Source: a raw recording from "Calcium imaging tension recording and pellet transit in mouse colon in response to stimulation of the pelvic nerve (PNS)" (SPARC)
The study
The authors stimulate the pelvic nerve of colons excised from adult mice to learn how it affects colonic motility. They use calcium imaging, tension recording and pellet transit. The flushed colon lies in a dish perfused with oxygenated Krebs-Ringer solution at 35 degrees.

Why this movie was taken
It is one of many recordings of the middle colon, made in mice with a calcium sensor in interstitial cells of Cajal (ICC), cholinergic neurons or nitrergic neurons. Here GCaMP6f is in Kit-positive ICC (grey, brighter when calcium rises). It is a single widefield view; "20x" in the name is probably the objective and "M" probably male. Stimulation is 20 Hz for 10 s; its onset is not given. There are 479 frames, each the mean of 5, spanning about 120 s if 0.05 in the name means seconds per original frame; averaging may blur fast events. Scale is uncertain. One contrast is used throughout (gamma 0.8). Movement, focus changes and bleaching are uncorrected, so brightness changes need not be calcium. The recording was not chosen for its content and may be uneventful.

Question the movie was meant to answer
Does the ICC calcium signal or the position of the tissue change during a recording with pelvic nerve stimulation, and if so, when and where?

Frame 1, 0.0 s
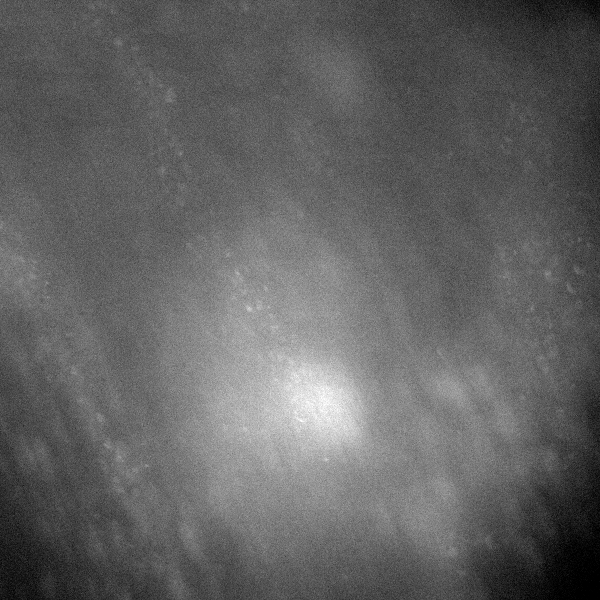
The mouse colon moves its contents through layers of smooth muscle controlled by enteric neurons and interstitial cells of Cajal (ICC). ICC lie in networks around the myenteric plexus, along the submucosal border of the muscle and among the muscle fibres. In work on mouse colon, calcium signals in ICC open ANO1 chloride channels, and the resulting depolarization spreads through gap junctions to the muscle. Acetylcholine and tachykinins from motor neurons generally raise ICC calcium, while nitric oxide lowers it. The pelvic nerve carries the parasympathetic supply, which reaches the wall directly or through the pelvic ganglia and recruits these enteric circuits. A 20 Hz train therefore tests whether this input excites ICC, inhibits them or does both in sequence, and whether the muscle then moves. In a published mouse study, the same 10 s, 20 Hz pelvic nerve train was given 30 s into each 2-minute video (PMC11937701). If this recording follows that protocol, which its file does not confirm, its first 30 s are a baseline.

At this moment the Kit-driven GCaMP6f gives a diffuse glow, strongest in one patch in the middle of the wall, with fainter oblique streaks nearby that probably follow a muscle layer. No ICC bodies or processes are resolved. The fine bright grains in loose oblique rows could be small cells or autofluorescent material and will serve as markers of tissue movement. The bright patch may be ICC with high calcium, but denser or out-of-focus labelled tissue would look the same, so one frame cannot establish activity or whether the muscle is relaxed.

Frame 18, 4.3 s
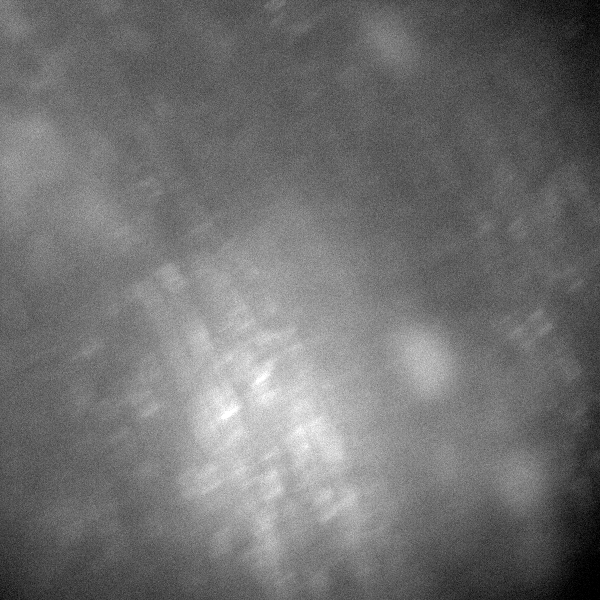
The ICC probably fire a calcium wave that passes from one set of parallel cells to the next, before the wall itself shifts far. Over the first 2 s, blurred elongated cells brighten first on the left, then through the middle and on to the right; by 2.8 s the left and middle cells have faded. The grains stay sharp and nearly in place until about 2 s, so movement or refocusing is an unlikely explanation for this early sweep. Neighbouring ICC may recruit each other through gap junctions, or shared motor nerves may trigger them in turn. At 3.0 to 3.5 s, about 3 s after they were last bright, the left rows light again. They are now thin and sharp while the grains are lost, so focus has changed, but a second wave is likely.

The wall then slides up and to the right, covering about a sixth of the field by 4.3 s and carrying the diffuse patches together. Contraction or the experimenter's adjustment could do this. The bright cells left of centre now look turned almost at right angles, but their streaks point along the travel and are about as long as one averaged frame's displacement, so this is motion smear of the same rows. The main patch stayed bright while the cells flashed, so it is probably out-of-focus labelled tissue rather than a calcium transient. If the nerve was stimulated at about 30 s, as in the published protocol, this activity is spontaneous.

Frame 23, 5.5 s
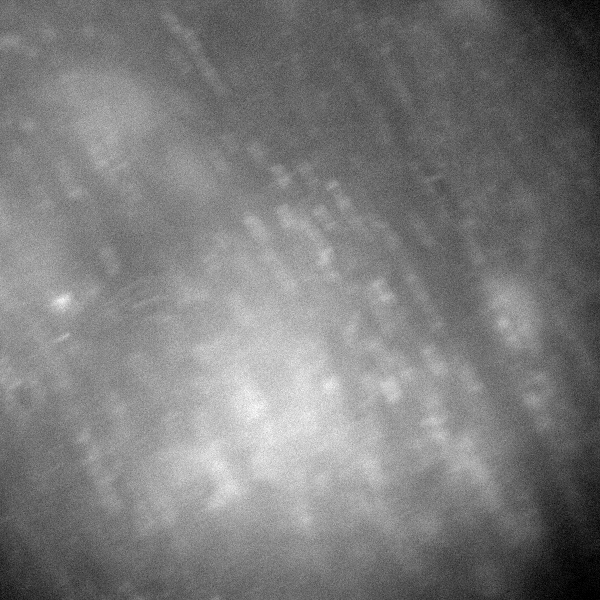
The muscle is probably still pulling on this part of the colon wall, which slides up and to the right throughout the 1.2 s by about a sixth of the field and slows by about a third toward the end. Both flanking patches and the smaller cells travel together, and the distance between the patches changes little, so this region seems to be carried by contraction elsewhere more than shortening itself. Adjustment of the dish remains possible.

As the slide slows and the focus changes, the smeared streaks shorten into rows of short bodies, probably parts of ICC running along one muscle layer. The bright cell on the left was carried in, not switched on. The bright rows gain on the tissue around them, shifting from left of centre toward the middle, as the second wave would if it were still spreading. They are also entering the brighter central glow, so this transient cannot be cleanly separated from the movement.

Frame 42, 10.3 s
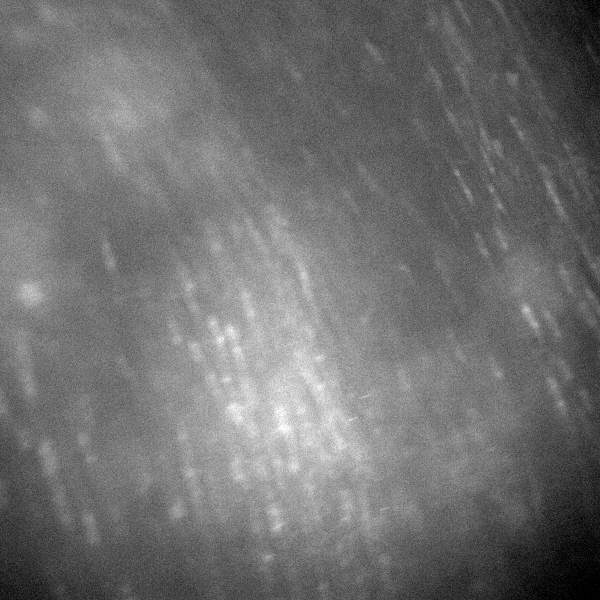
The wall reaches the end of its slide and starts back, as it would if the muscle pulling on it had relaxed. The bright cell on the left slows, turns at about 8 s and then retreats faster, passing its position at 5.5 s. The large patches also turn at 8 to 9 s but move back less and keep their spacing. That mismatch suggests layers at different depths shearing past each other more than the whole dish being moved, although a local stretch would also fit.

The ICC probably send another calcium wave across the wall during the turn. The brightest cells shift from the upper left across the centre to the right flank, and between 6.5 and 8.5 s this bright band advances about a sixth of the field relative to the tissue while the wall itself moves only about 4%. Left-central cells light again by 10.3 s. The grains reappear at 7 to 8 s and then vanish, so tissue tilting through focus probably contributes to what is sharp. As the focus sharpens, the short bodies resolve into long, thin parallel cells, the form expected of ICC lying among the fibres of a muscle layer. Fine curved lines cross these rows beside the bright left cell at about 6.5 s, while the wall is moving slowly, and may be fibres at another depth.

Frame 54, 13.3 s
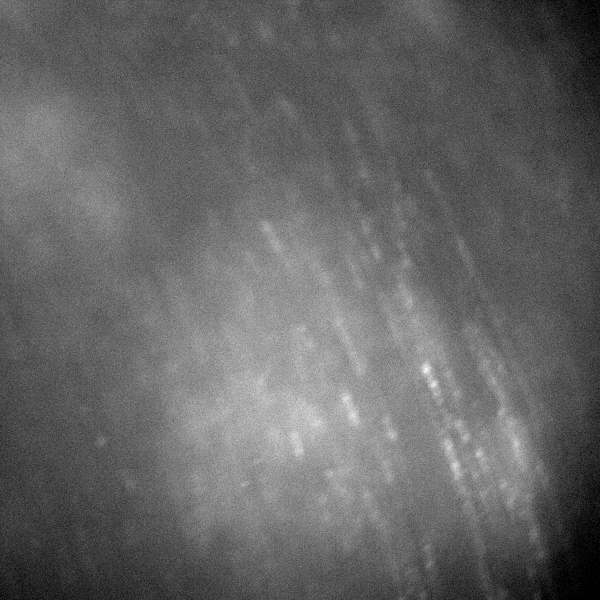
The muscle is probably still relaxing, so the colon wall keeps sliding back down and to the left, with a brief downward pull near 11.3 s that smears the cells along the direction of travel. From 11.8 s the slide becomes steadier and mainly leftward. The upper-left patch and the sharp cells now travel about equally far, so the shear between layers I suggested at 10.3 s is not evident here.

The ICC stay in parallel rows along the muscle fibres and probably carry the next calcium wave from left to right. Central cells stand out until about 12.3 s and then dim, while a beaded row on the right emerges by 12.8 s and stays bright. The bright band therefore advances by about a quarter of the field relative to the tissue while the wall itself slides the other way, and the broad light over each region rises in the same order, as a calcium rise would produce and loss of focus alone would not. The right-hand row also sharpens as it brightens, so tilt adds to its appearance. The central glow stays put as cells cross it, favouring uneven illumination or fixed background over calcium activity there.

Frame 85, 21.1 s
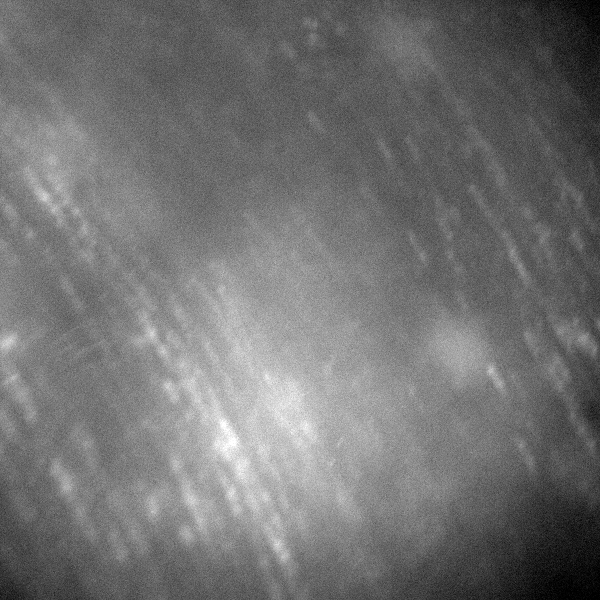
The ICC probably fire repeated calcium waves that cross the wall from left to right, at right angles to the cells' long axes. Left and far-right cells are bright at 14.6 s, central cells at 15.8 s and right-hand cells at 17.1 s. The sequence resumes left of centre at 18.6 s and reaches the right again by 19.8 s. At 21.1 s, left rows light up while the right flank is still bright, as if a new wave enters before the last has left.

The wall turns near 15 s and then slides up and to the right, by about a sixth of the field over the interval, but the waves outrun it: from 18.6 to 20.1 s the bright band gains nearly a fifth of the field on the tissue, which itself moves only about 5%. The cell beside the rounded right-hand patch is bright at 17.1 s, lost at 18.6 s and back by 19.8 s, while grains elsewhere stay sharp. Rocking of the deeper cells may still add to the changes.

Recurrence every 3 to 4 s suits gap-junction-coupled pacemaker ICC: in other mouse colon work, submucosal ICC send calcium waves through their network about 15 times a minute and pace the muscle (PMC7806270). These waves precede the 30 s stimulus time used in the published protocol, so they are probably spontaneous.

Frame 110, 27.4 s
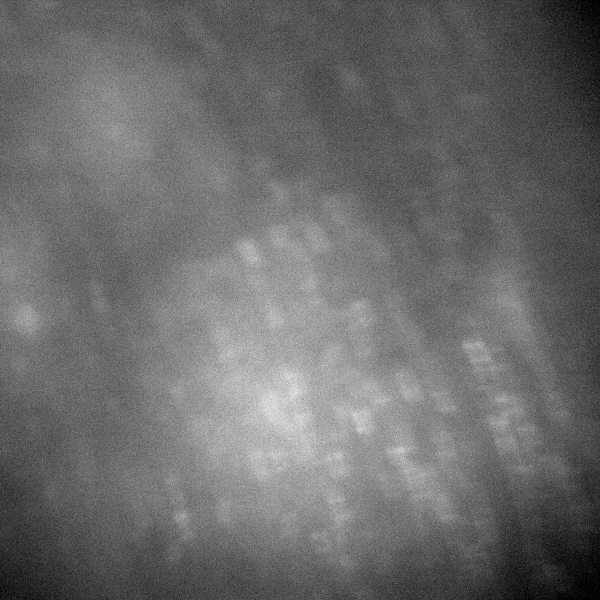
The ICC probably send two more calcium waves across the wall, while the muscle moves it back and forth on a looser schedule. Activation spreads from left rows into the centre at 22.1 s and toward the right at 23.1 s, leaving mainly the far-right flank lit by 24.1 s. At 25.4 s central cells light while the right flank is still bright, repeating the overlap at 21.1 s about 4 s later. By 27.4 s the remaining bodies are mostly on the right, though blurred.

The wall keeps sliding up and to the right until about 24 s, ending a drift that began near 16 s and spanned more than one wave. It drops back by 26.4 s and starts rightward again by 27.4 s. Only this last slide begins just after central ICC light, so a slow wave may trigger it, but the pairing is not consistent. At 25.4 to 26.4 s, spindle-shaped bodies with long processes and occasional side branches finally resolve, a form suited to cell-to-cell spread. Nerve involvement remains untested here.

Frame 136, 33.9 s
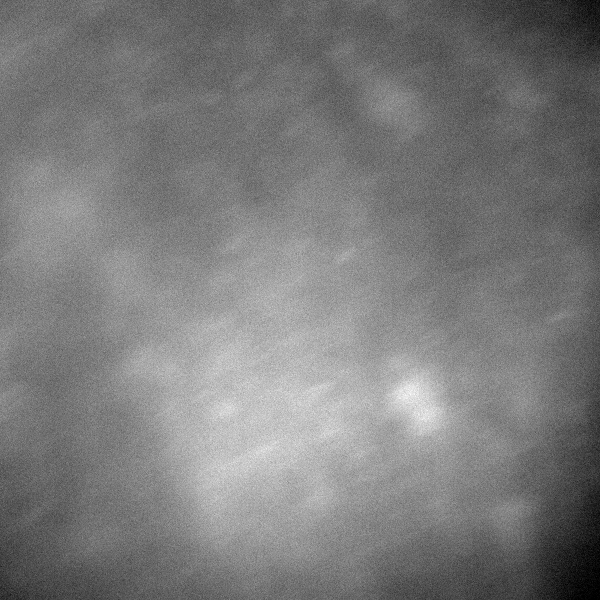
The ICC send another calcium wave across the wall, and then the colon makes a larger movement, probably a strong contraction nearby that the pelvic nerve may have driven. At 28.4 s only far-right cells remain lit; left and central rows brighten almost together by 29.6 s, about 4 s after the last central activation. By 30.6 s the upper-left rows fade as the far-right flank lights. The left marker cell barely moves and the upper grains stay visible, so this is among the best evidence so far for a real wave.

From about 30.8 s the wall jerks down and to the left, carrying the patches together by about a third of the field before it turns near 33.2 s, and it has partly reversed by 33.9 s. The start fits a train given at 30 s, as in the published protocol, in which the pelvic nerve activated some cholinergic neurons within 1 s and evoked a contraction of the middle colon (PMC11937701). Five other recordings of this dataset also begin unusually large displacements at about 31 to 36 s. In this wall, however, a slide of similar speed occurred near 4 s, so timing rather than size points to the nerve, and the file does not record the stimulus. The right-hand patch brightens as it sharpens and enters the brighter centre, so calcium need not have risen. Blur hides whether the next wave occurs.

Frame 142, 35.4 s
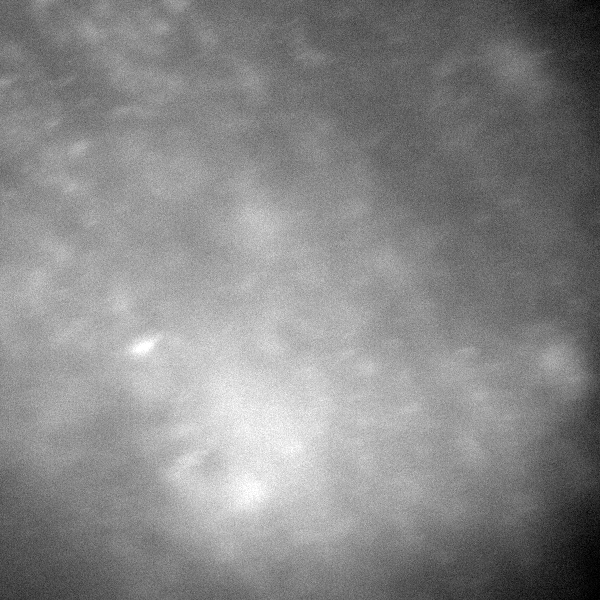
The colon wall rebounds from the large pull seen at 33.9 s, probably as that contraction relaxes or an opposing one takes over. Tissue slides up and to the right by about a quarter of the field in 1.5 s, slowing modestly after 34.6 s without stopping. The right-hand and lower patches and the bright left cell stay almost evenly spaced, so this region is mostly carried by force from elsewhere. The upper patch travels slightly less, hinting at local strain or a difference in depth. Dish adjustment remains possible.

No new ICC calcium wave can be separated from this movement. The left cell enters already bright and becomes more compact and intense as the slide slows and small bodies in the upper left sharpen, so focus and reduced smear can explain its gain. The right-hand patch dims as it leaves the central glow, which stays nearly fixed while tissue crosses it. This supports uneven illumination, not a calcium transient, for the patch's earlier brightening.

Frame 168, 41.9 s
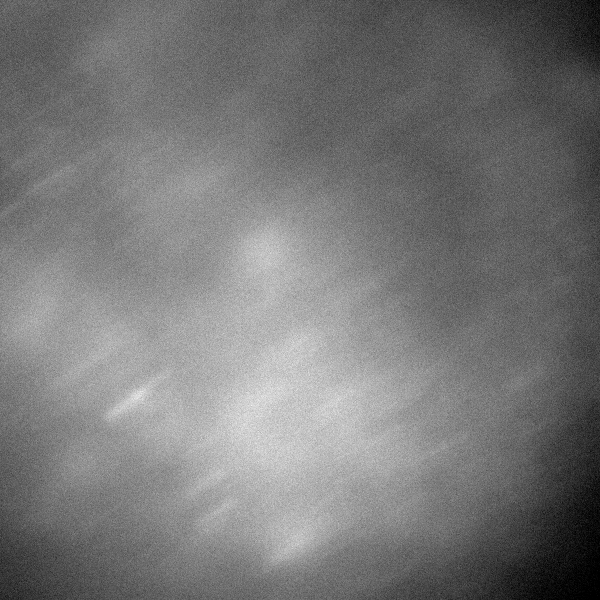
The ICC probably fire another strong calcium wave once the rebound ends, and the wall then rests before being pulled again. At 36.4 s the upper-left rows and the patches in the middle of the wall are bright together. By 37.7 s both have faded, although the wall has barely moved and the grains are sharper. Loss of the in-focus ICC layer may add to the fading, but uneven illumination cannot explain it, so part of the central glow is probably real ICC calcium.

The bright left "cell" resolves into a cluster in an oblique line of grains, and it stays bright when the rows dim. It is probably autofluorescent or non-ICC material and reports position, not calcium.

The wall drifts slowly down and to the left until 39.7 s. Upper rows reappear at 39.7 to 40.9 s, about 4 s after the last wave, as the wall shifts up and right, but defocusing grains make a new wave uncertain. By 41.9 s it has been displaced down and left, smeared by rapid motion, probably another contraction.

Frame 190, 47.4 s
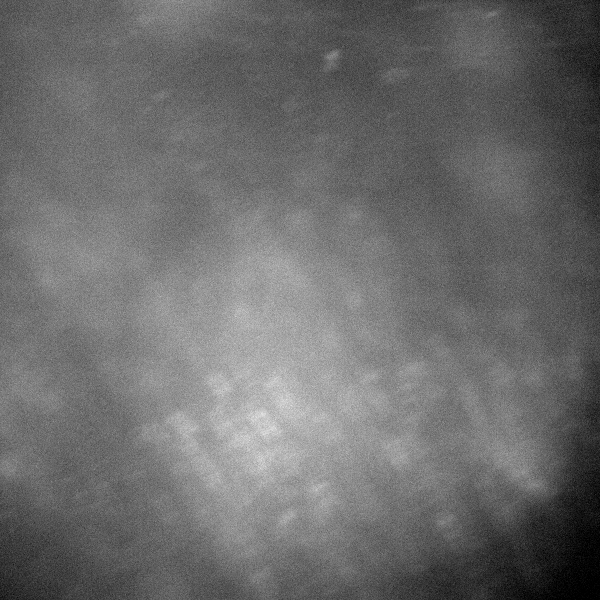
The muscle probably completes one pull-and-relax cycle and begins another, carrying the colon wall down and to the left, back, and out again. The marker cluster reaches its first turn near 42.9 s, returns until about 44.7 s, then slides away until it is faint at the left edge by 47.4 s.

The ICC picture largely follows movement. At 42.9 and 45.7 s, with the wall in nearly the same place and moving, the central rows look like a grid of short bodies; near the turn at 44.4 to 44.7 s, when the wall slows, long parallel cells appear on the left. Smear across the rows explains much of this switch, with a change of focus. The left-then-central order also fits the next calcium wave, but cannot establish it. The bright central rows at 46.4 s travel with the marker, then dim by 47.4 s, through focus loss or falling calcium.

Thin lines cross the rows beside the compact marker at 44.4 s, when the slide is slow. They are longer than the remaining smear, so they are probably fibres at another depth; the similar lines at 45.7 s run along the faster travel and could be smear.

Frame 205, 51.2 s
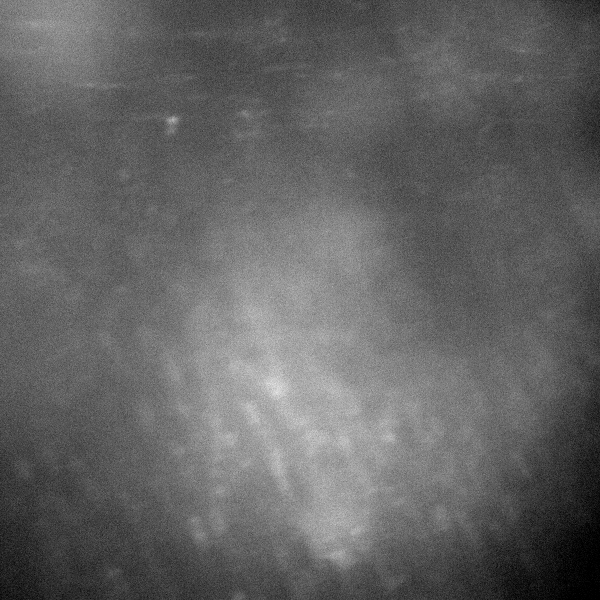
The muscle probably keeps pulling the colon wall down and to the left, completing no turn here. The compact grains in the upper wall slide at a nearly constant rate, slowing modestly in the last half second. The rounded right-hand patch travels farther than these grains, and the upper-left patch less, so the wall is probably shearing or rotating slightly; parallax between layers is the alternative.

No new ICC calcium wave can be separated from this slide. The central grid dims by 48.7 s as it moves left, and other cells brighten as they enter the fixed central glow. The long cell beside the rounded patch also brightens on its way in, standing out at 50.0 to 50.7 s. That is about 4 s after the central rows at 46.4 s, so a wave remains possible.

Thin, nearly horizontal fibres sharpen in the upper wall, crossing the ICC rows. They are much longer than the remaining smear, and the grains stay compact, which supports another muscle layer.

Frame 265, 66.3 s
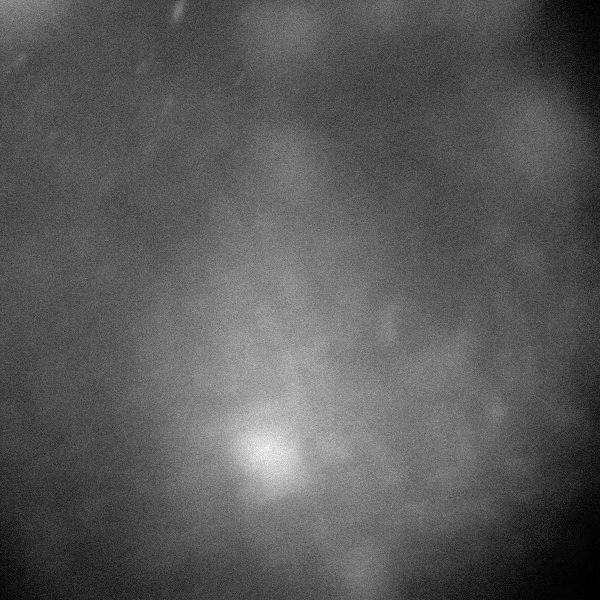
The muscle probably lets the colon wall come nearly to rest and then pulls or releases it back, while the ICC rhythm returns to view. The marker cluster slows in its slide down and to the left, turns at about 56 to 59 s after the wall has travelled most of a field width since 44.7 s, then returns faster, smeared by 66.3 s as it nears the upper edge. The reversal comes some 25 to 30 s after the first large pull at 31 s; in the published study the pelvic nerve evoked middle-colon contractions as large and long as spontaneous ones, lasting about 40 s (PMC11937701). One long nerve-evoked contraction could therefore explain the excursion, though no stimulus mark proves it. The distance between the marker and the right-hand patch shrinks modestly, by perhaps 5 to 15%, by 63.8 s, so local muscle shortening is plausible, though shear between depths or tilt could do the same.

From 51 to about 57 s no clear calcium transient appears, but the view lies on other tissue and other layers, with irregular fibres crossing the rows at 53.7 s. Then long beaded ICC across the lower wall brighten and fade three times, at about 57.5, 61.3 and 64.8 s. The second is clearest: left rows at 60.3 s, the whole lower wall at 61.3 s, mainly the right at 62 s, and almost none by 62.7 s, with the wall moving slowly. This is the left-to-right wave again, at 3.5 to 4 s intervals.

The intense lower patch at 66.3 s was carried into the brighter centre, which explains much of its gain without calcium.

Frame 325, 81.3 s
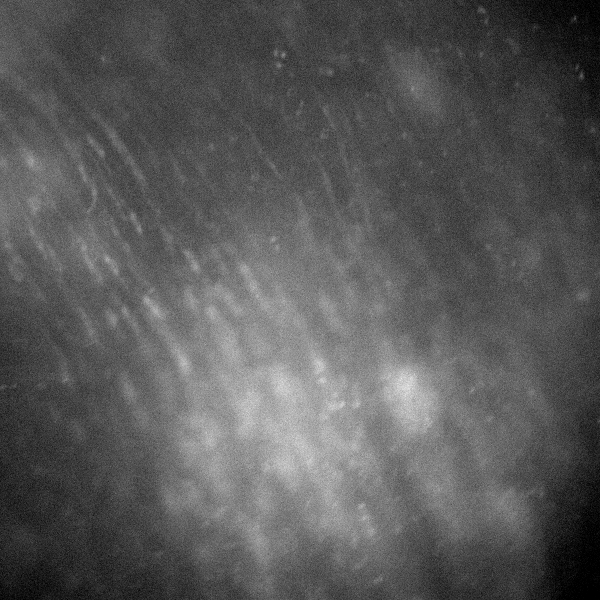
The ICC probably keep firing calcium waves about every 4 s while the wall settles and shifts more gently. The rounded right-hand patch moves up and to the right by 68.8 s, drops back left and lingers there until about 75 s, swings right again by 78.8 s and has begun to return.

Rows light on the left at 67.5 s and reach the right by about 69 s. At 68.8 s the ICC are clearly resolved: spindle-shaped bodies joined into long parallel rows by thin processes. One beside the patch far outshines equally sharp neighbours, so its calcium may be high, though it may simply carry more sensor. Left rows light again at 71.5 s and the centre and right follow by about 72.6 s, then fade by 74 s. During that wave the wall hardly moves and the grains stay sharp while the ICC, at another depth, stay blurred, so a calcium rise explains the flash better than refocusing. A fainter activation comes near 77 s. Left rows brighten again at 80 s, and the centre has joined by 81.3 s.

At 78.8 s ICC are sharp on the far right and grains on the left; by 81.3 s this has reversed. The wall therefore also tilts, which affects which cells look sharp.

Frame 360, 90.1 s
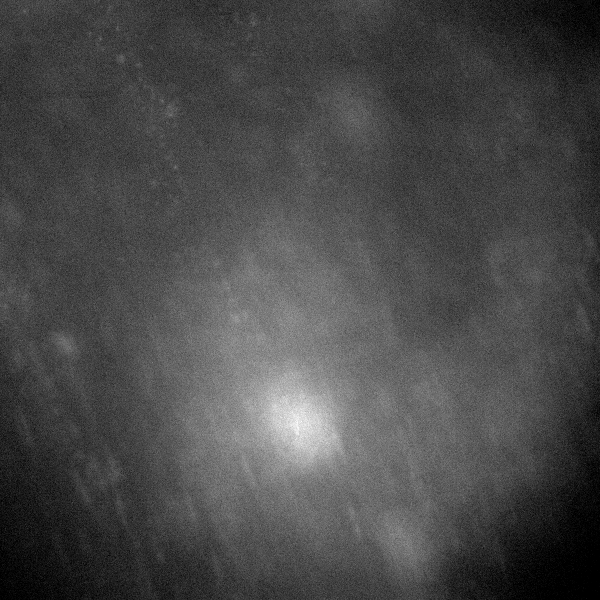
The ICC probably finish one left-to-right calcium wave and then send one the other way, from right to left, across a nearly still wall. The first, already bright on the left and centre at 81.3 s, lights the centre and right by 82.3 s, is strongest on the right at 82.8 s and has almost gone by 84 s; thin, faint processes then appear at the lower left. The wall slides left and slightly down meanwhile, slowing by 84.4 s, and from 85.9 s the rounded patch stays almost in place.

Over that rest, activation starts in the far-right rows at 85.6 to 85.9 s and passes to right-centre at 87.1 s and to the centre and left at 88.6 s, leaving mainly lower-left cells by 90.1 s. The cell beside the patch is bright at 82.8 s, lost by 84.4 s, bright again at 87.1 and 88.6 s, and gone at 90.1 s. It stays bright while blurred at 88.6 s, and the broad light over each region rises in the same right-to-left order, so focus loss alone explains the sequence poorly.

The two waves are about 6 s apart at the middle of the wall, longer than the usual 4 s, as if a new pacemaker site on the right took over. Such waves need not visibly move the wall; nerve involvement remains untested.

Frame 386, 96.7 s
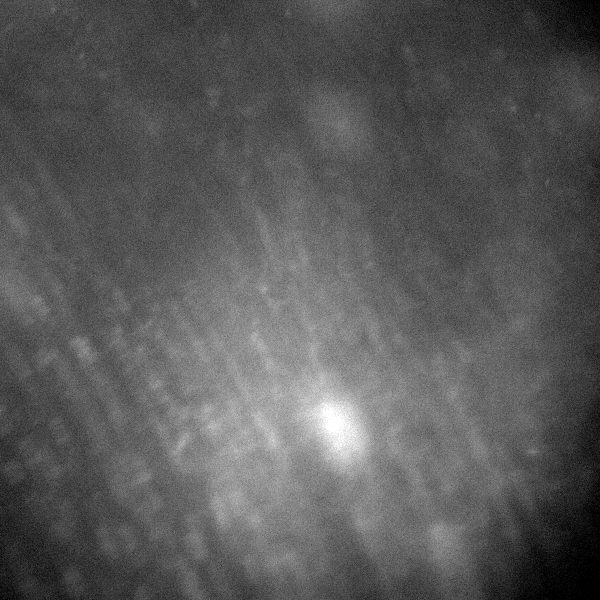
The ICC probably fire another calcium wave, again starting on the right, as the wall is pulled left and down and then released. Rows on the right light at 91.6 s, the centre joins by 91.9 to 92.1 s, and by 92.4 s spindle-shaped bodies and thin processes are bright together across the lower two-thirds of the view, showing the parallel rows more clearly than at 68.8 s. Branches link neighbouring rows, suiting cell-to-cell spread. The spread takes under a second, faster than the wave before it. By 93.4 s mainly thicker cell bodies remain. At 94.4 s the central cluster is faint while some far-right cells persist; almost all fade by 95.6 s. Broad, blurred left rows appear at 96.2 s and by 96.7 s most of the view is brightening, probably the next wave.

The whole-field signal peaks at 87.9 and 92.4 s, keeping the roughly 4.5 s rhythm. Fast motion smears the image at 91.1 s and the bodies soften after 92.4 s, so movement and focus shape some of the detail.

The wall turns near 93.4 s, with patches and grains travelling together. The glow's intense core moves with them, so that core is tissue, not fixed illumination as I had suggested for the glow. Nerve involvement remains unshown.

